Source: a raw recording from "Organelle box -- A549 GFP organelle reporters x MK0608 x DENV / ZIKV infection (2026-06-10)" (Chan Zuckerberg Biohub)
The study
Live A549 human lung adenocarcinoma cells, each well carrying one GFP organelle marker and one mCherry virus reporter, are filmed with or without dengue or Zika virus, and with the antiviral MK-0608, which blocks viral genome replication, or its solvent DMSO.

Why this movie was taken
It is one of 16 fields of the well given dengue virus plus 30 uM MK-0608 (well D1); fields may overlap and are not independent replicates. Companion movies show uninfected cells with drug or DMSO, and dengue with DMSO. Top left: GFP-SEC61B (endoplasmic reticulum). Top right: label-free phase, one plane. Bottom left: mCherry pAL40, a dengue infection sensor. Bottom right: merge, GFP green, mCherry magenta. From general knowledge, not the record, such sensors are anchored in the endoplasmic reticulum and enter the nucleus once cut by the viral protease. Spinning-disk confocal; 0.352 µm per pixel; four frames, 0, 6, 12 and 18 h after the first, which came a few hours after virus was added (dose not given). GFP is a maximum projection that may miss part of the cells' depth. Fluorescence is reduced in size, at gamma 0.7 and fixed contrast; bright parts can saturate. Bleaching, drift and focus are uncorrected. Cells can move, divide or detach unseen between frames.

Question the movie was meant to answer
In dengue-exposed cells given MK-0608, do the sensor's distribution, the endoplasmic reticulum marker and the cells' appearance change over 18 h, and if so how?

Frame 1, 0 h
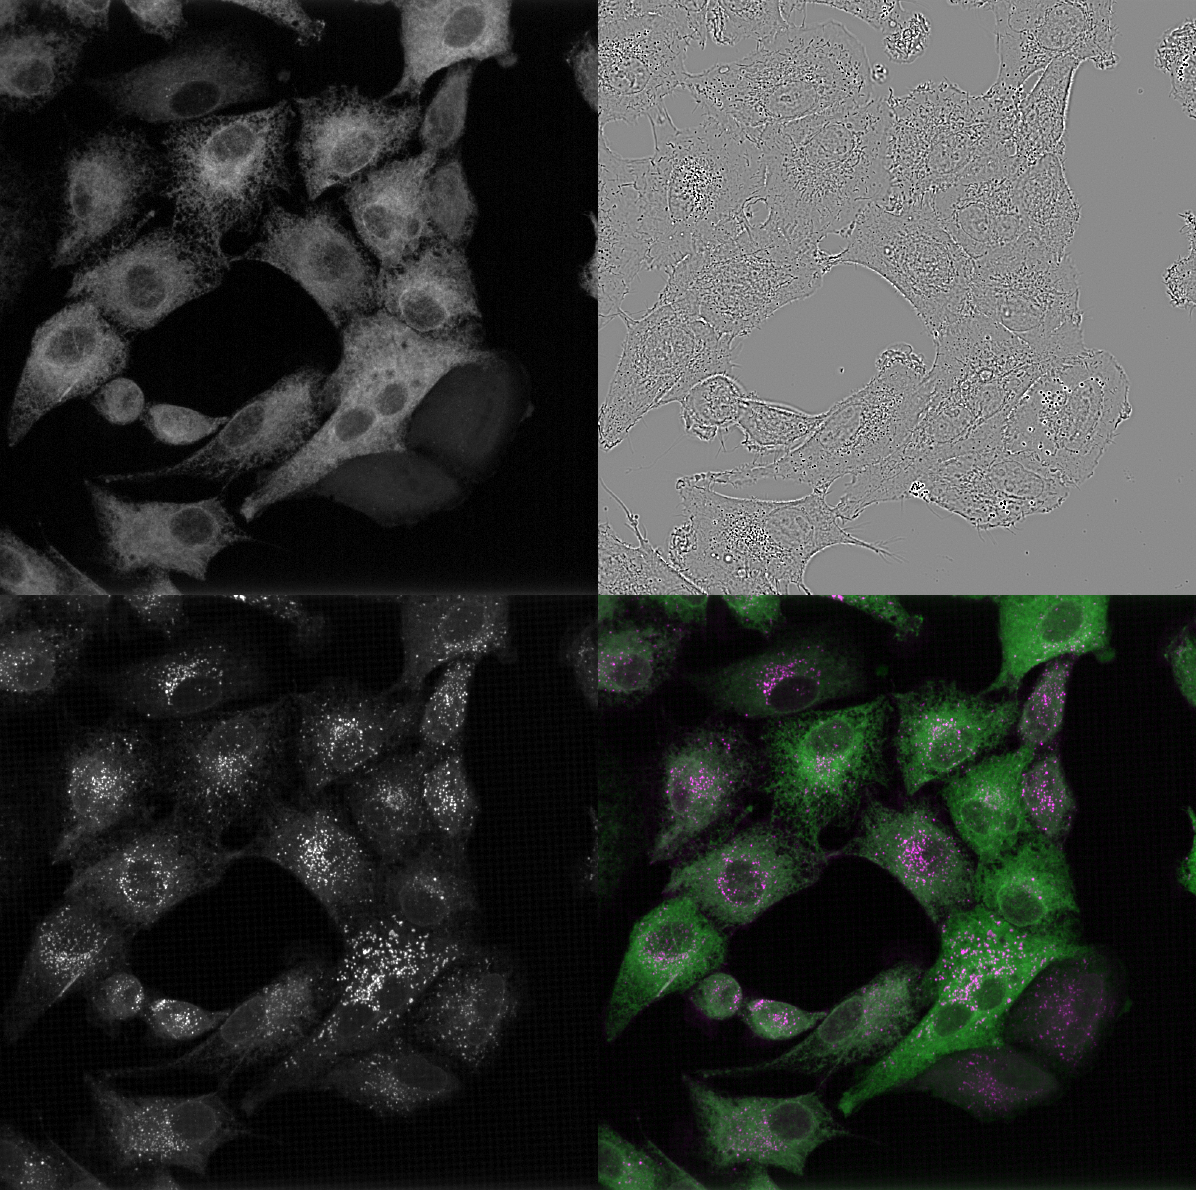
These A549 cells carry two reporters of one organelle. GFP-SEC61B, part of the translocon through which new proteins enter the endoplasmic reticulum (ER), traces that membrane as a fine peripheral mesh, a denser perinuclear region and a rim at the nuclear envelope. Dengue normally translates its polyprotein at the ER, cuts it partly with its NS2B-NS3 protease, and remodels the membrane into replication sites. In sensors of this kind, the same protease frees mCherry to enter the nucleus. MK-0608, a nucleoside analogue, acts on the viral polymerase rather than the protease, so it should limit cleavage indirectly, by keeping viral protein scarce.

A few hours after virus addition, the sensor looks largely uncut: most nuclei are darker than the surrounding cytoplasm, where a faint ER-like haze accompanies bright, often perinuclear puncta. Those puncta rarely match SEC61B structures and are probably mCherry accumulating in lysosomes, or sensor aggregates, rather than viral sites. Uncut sensor cannot tell uninfected cells from early or suppressed infection.

The cells are mostly spread and attached, with an intact ER network. They already vary: two neighbours express little SEC61B, one of them with vacuole-like bodies in phase, another cell appears binucleate, and two small, compact cells lie beside the gap.

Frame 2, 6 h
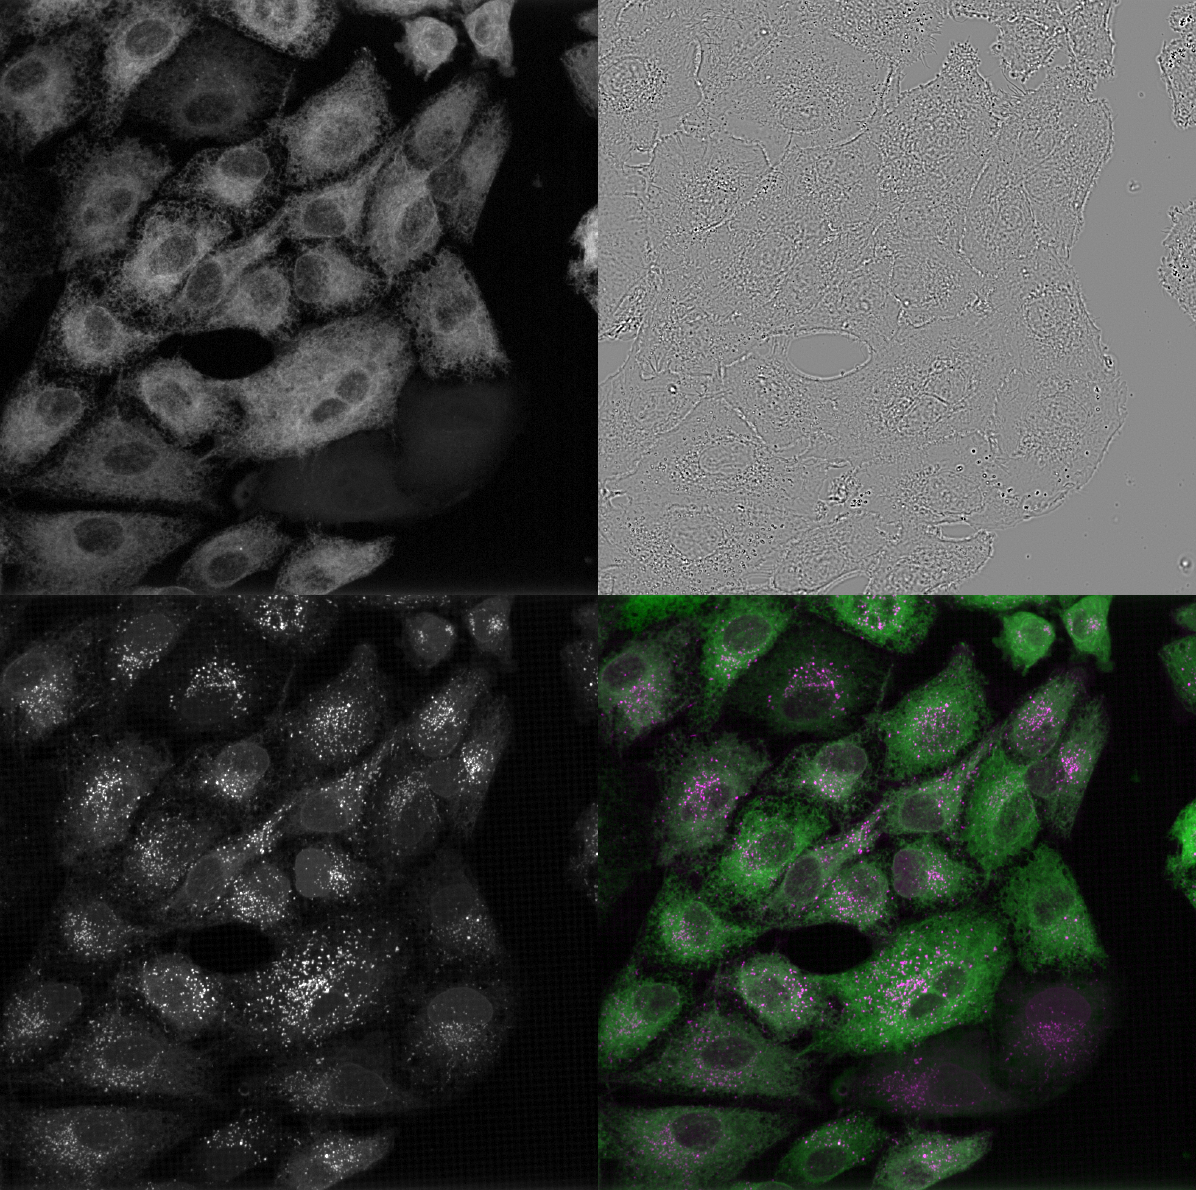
A minority of cells now hold mCherry in the nucleus, as expected if some sensor has been cut. In one of the two SEC61B-poor neighbours the nucleus now outshines the surrounding cytoplasmic haze; a cell above the shrinking gap shows the same, and several others have nuclei about level with their cytoplasm. Most remain dark or unclear. MK-0608 would not stop translation of incoming viral RNA, so a little protease could be made without replication; incomplete inhibition is also possible. Infection-independent cleavage or leakage is less likely, because uninfected companion fields, with or without drug, show no such clearly bright nuclei. In the one dengue field given DMSO that was compared, bright nuclei are already widespread at this time, so the response here looks held back.

The cell layer looks healthy. Cells have spread or migrated into the gap, narrowing it from about 75 to 42 µm and removing roughly four fifths of its area, and more cells now crowd around it, through division, migration or both. The two compact cells can no longer be identified; they may have spread out. SEC61B still traces a peripheral mesh and nuclear rims, with no obvious ER collapse, and perinuclear puncta persist, including in cells with dark nuclei, so they do not report cleavage.

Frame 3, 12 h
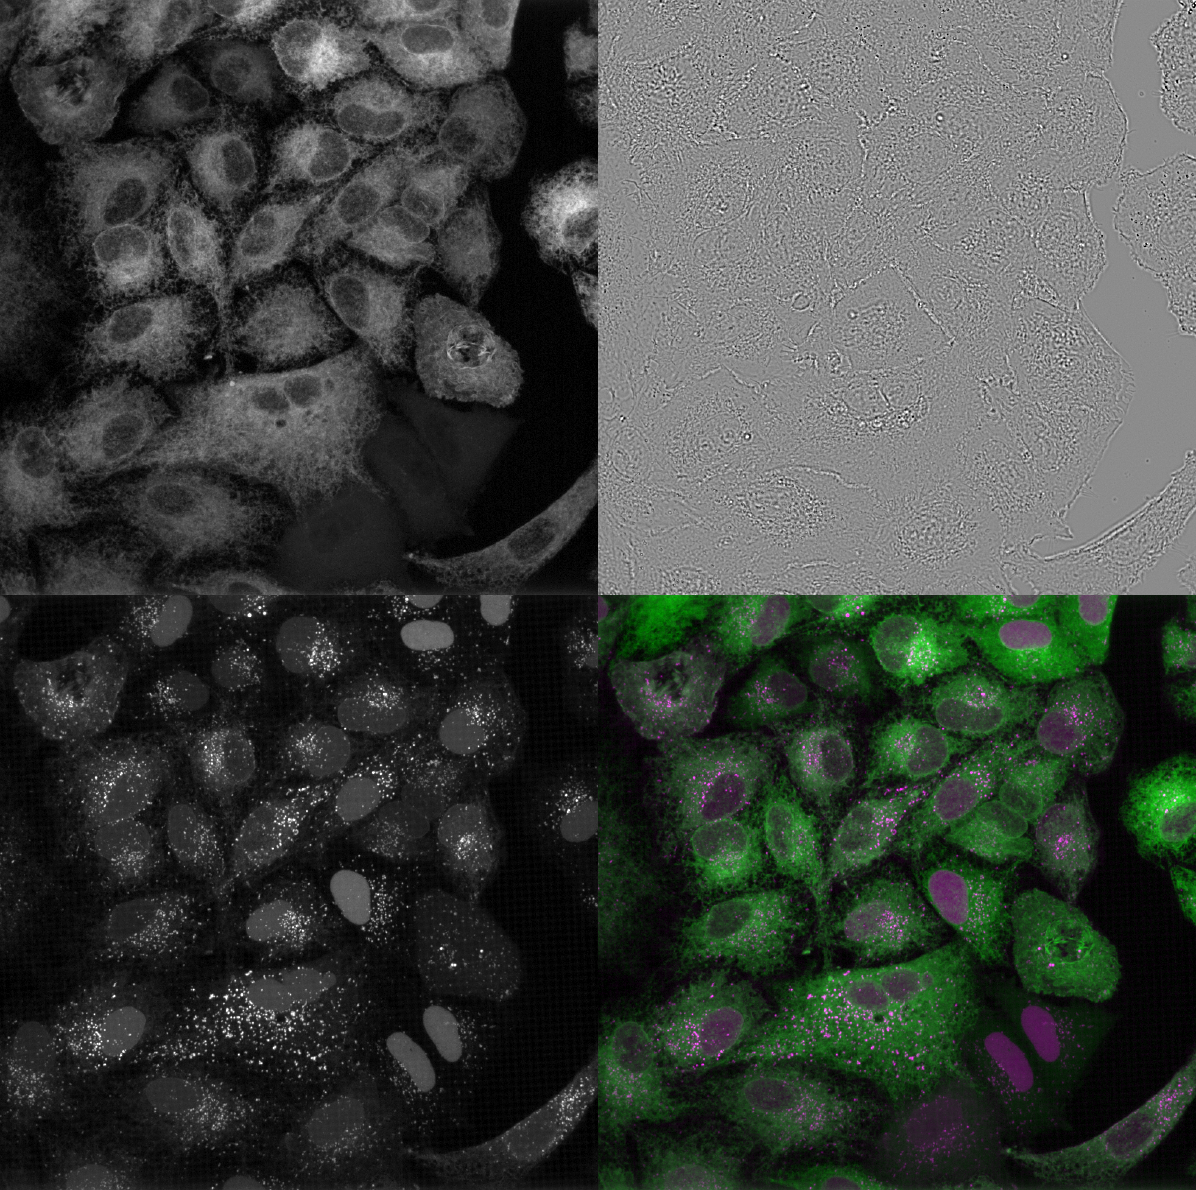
Free mCherry is accumulating in more nuclei, so sensor cleavage has continued despite MK-0608. Roughly a third of cells now have nuclei clearly brighter than their cytoplasm, including the cell above the former gap, several at the upper edge and, more weakly, the binucleate cell; others remain dim or level. Residual replication, or slow cleavage by protease made from incoming RNA, could explain this. Leakage or host cleavage is a poor explanation: nuclei in the uninfected companion fields do not brighten, while in the dengue field given DMSO most nuclei are already bright.

The SEC61B-poor cell positive at 6 h appears to have divided: two side-by-side SEC61B-poor cells now have similarly bright nuclei, while the dimmer SEC61B-poor neighbour persists. If so, daughters inherited the cleaved mCherry or protease, and positive cells can increase without new infection. Near the upper edge, a cell with moderately low SEC61B has probably divided too, into two neighbours whose nuclei are only weakly positive.

Two other cells have lost a clear nuclear outline, with SEC61B disrupted around a central zone, probably mitosis. The layer has closed its gap, and most cells keep an ER mesh. SEC61B is, however, now denser beside the nucleus in a sensor-positive cell at the upper edge and in one across the free space, perhaps early ER clustering, with no obvious cytopathic damage.

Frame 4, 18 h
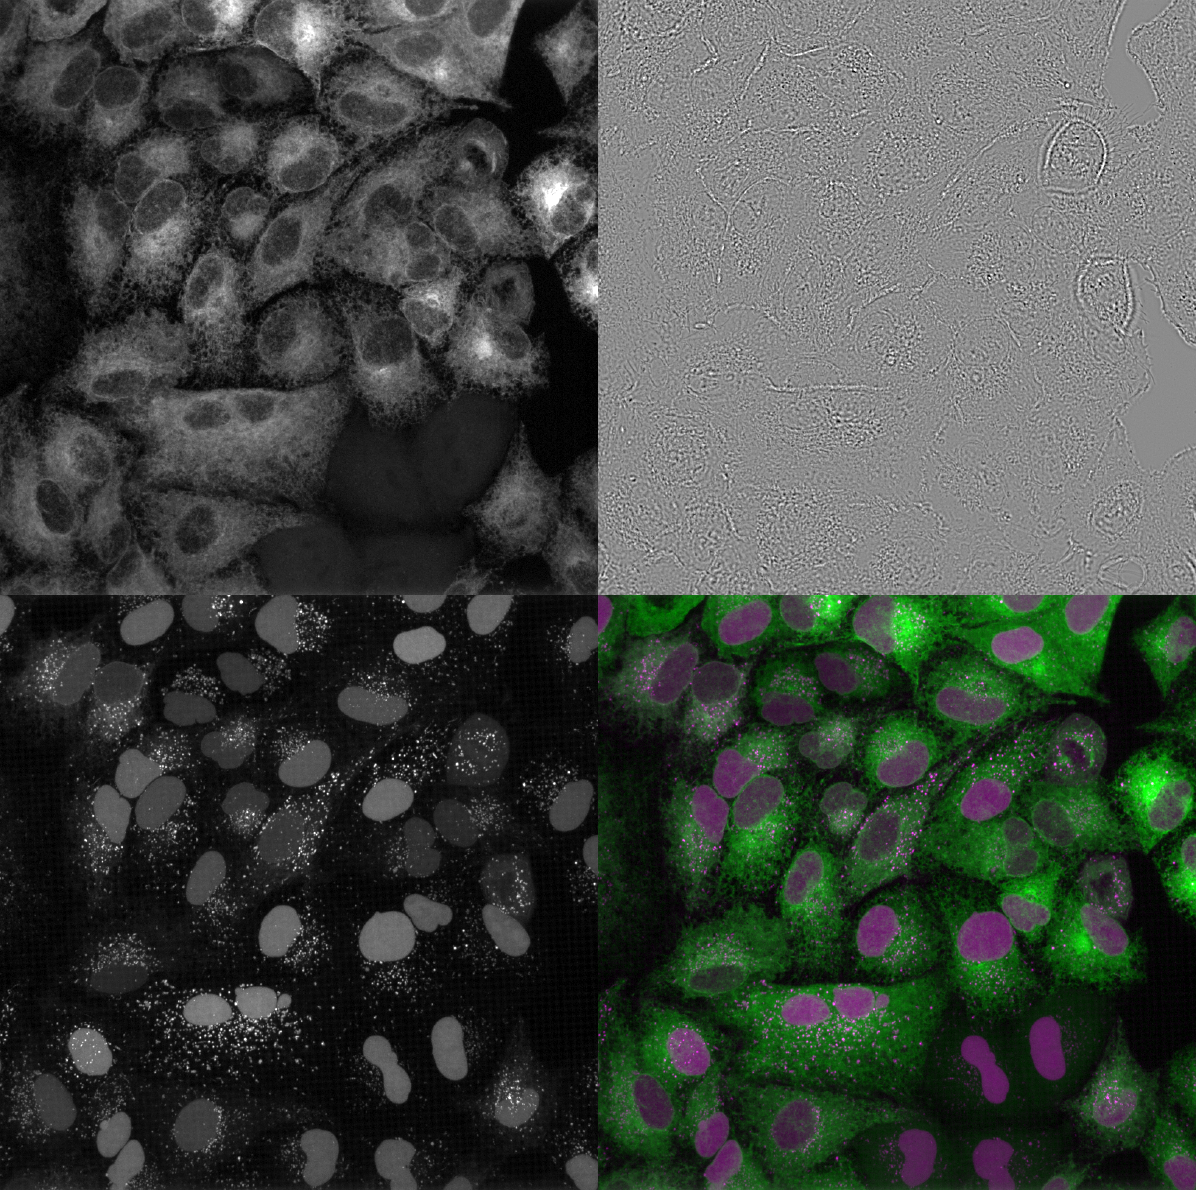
Free mCherry has now entered most nuclei, so the sensor response has spread from about a third of cells to a clear majority, about two thirds or more, despite MK-0608. The binucleate cell has become strongly positive in both nuclei, while cytoplasmic haze has faded in many cells, as expected if ER-anchored sensor is being cut. A few nuclei stay dim. The uninfected companion fields, with or without drug, show no comparable rise even now, so the change depends on virus and most likely reports viral protease. The dengue field given DMSO reached this state about 6 h earlier, and its nuclei are somewhat brighter, which fits partial or delayed inhibition rather than a full block; in other work the drug's half-effective dose against dengue is 5 to 15 µM [PMC4862633].

Proliferation continues. Two newly rounded cells near the layer's edge exclude SEC61B from a central zone and hold no concentrated mCherry there, as in mitosis after the nuclear envelope opens. Beside the SEC61B-poor pair, the dim neighbour has probably divided too, since two SEC61B-poor cells with bright, indented nuclei now lie there. Several nuclei are lobed, as some are in uninfected cells.

SEC61B still marks mesh and nuclear rims, but several sensor-positive cells now carry dense SEC61B beside the nucleus. This resembles, in milder form, the masses common in the dengue-DMSO field and the perinuclear ER clusters where flaviviruses replicate [PMC10754076]; occasional dense ER in uninfected cells keeps that reading tentative. The layer shows no obvious cytopathic loss.

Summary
SEC61B and the mCherry sensor both report on the endoplasmic reticulum (ER), where dengue makes and cuts its polyprotein. In sensors of this kind, the viral protease frees mCherry to enter the nucleus; MK-0608 should limit this indirectly, by blocking genome replication. At 0 h most nuclei were darker than their cytoplasm or level with it, so the sensor looked largely uncut, apart from bright puncta that are probably lysosomal mCherry or aggregates and are just as abundant in uninfected cells. At 6 h a minority of nuclei held mCherry. By 12 h roughly a third were clearly brighter than their cytoplasm, and by 18 h a clear majority were, while cytoplasmic haze faded in many cells. Nuclei in the uninfected companions did not brighten, so the rise most likely reports viral protease made from incoming RNA, residual replication or both. The cells meanwhile closed their gap by 12 h and apparently kept dividing: mitosis-like cells appeared at 12 and 18 h, and the two SEC61B-poor cells became four. SEC61B kept its mesh and nuclear rims, but from 12 h some sensor-positive cells had dense SEC61B beside the nucleus. There was no obvious cytopathic loss.

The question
Largely answered. Sensor distribution changes clearly: mCherry moves from cytoplasm to nucleus, in a few cells at 6 h, more at 12 h and most at 18 h, although some nuclei stay dim. Uninfected fields with drug or DMSO show no comparable change, so it depends on virus. A dengue-DMSO field was widely positive by 6 h and almost fully by 12 h, whereas this field and another from the same well lagged by about 6 h and ended with somewhat dimmer nuclei, so MK-0608 appears to delay the response rather than abolish it. The ER marker changes modestly: a few compact juxtanuclear masses by 18 h, where the dengue-DMSO field has many, and uninfected cells only occasional ones. The cells become more crowded and apparently keep dividing, without obvious damage. With one dengue-DMSO field, two fields of one drug well and 6 h gaps, the size of the delay, individual cell histories and infection timing remain uncertain.

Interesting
First, the SEC61B-poor cell that was positive at 6 h probably divided by 12 h into two similarly bright cells. Inherited mCherry or protease could therefore multiply positive cells without new infection. I am fairly confident of the division, less so of inheritance; frequent imaging with lineage tracking and staining for NS3 would test it.

Second, dense SEC61B beside the nucleus appears only in some sensor-positive cells here and is much commoner in the dengue-DMSO field. Flaviviruses gather ER into perinuclear replication sites [PMC10754076], so protease activity may become visible in drug-treated cells before ER clustering does. Bright dense ER also occurs in a few uninfected cells, so staining for double-stranded RNA and NS3 is needed. Lobed nuclei occur in uninfected cells too and are not by themselves a sign of virus or drug.

Third, the binucleate cell had abundant puncta from 0 h, yet its nuclei became strongly positive only by 18 h. Puncta may hold sensor beyond the protease's reach. This is tentative; LAMP1 staining and blotting for cut and uncut sensor would help.

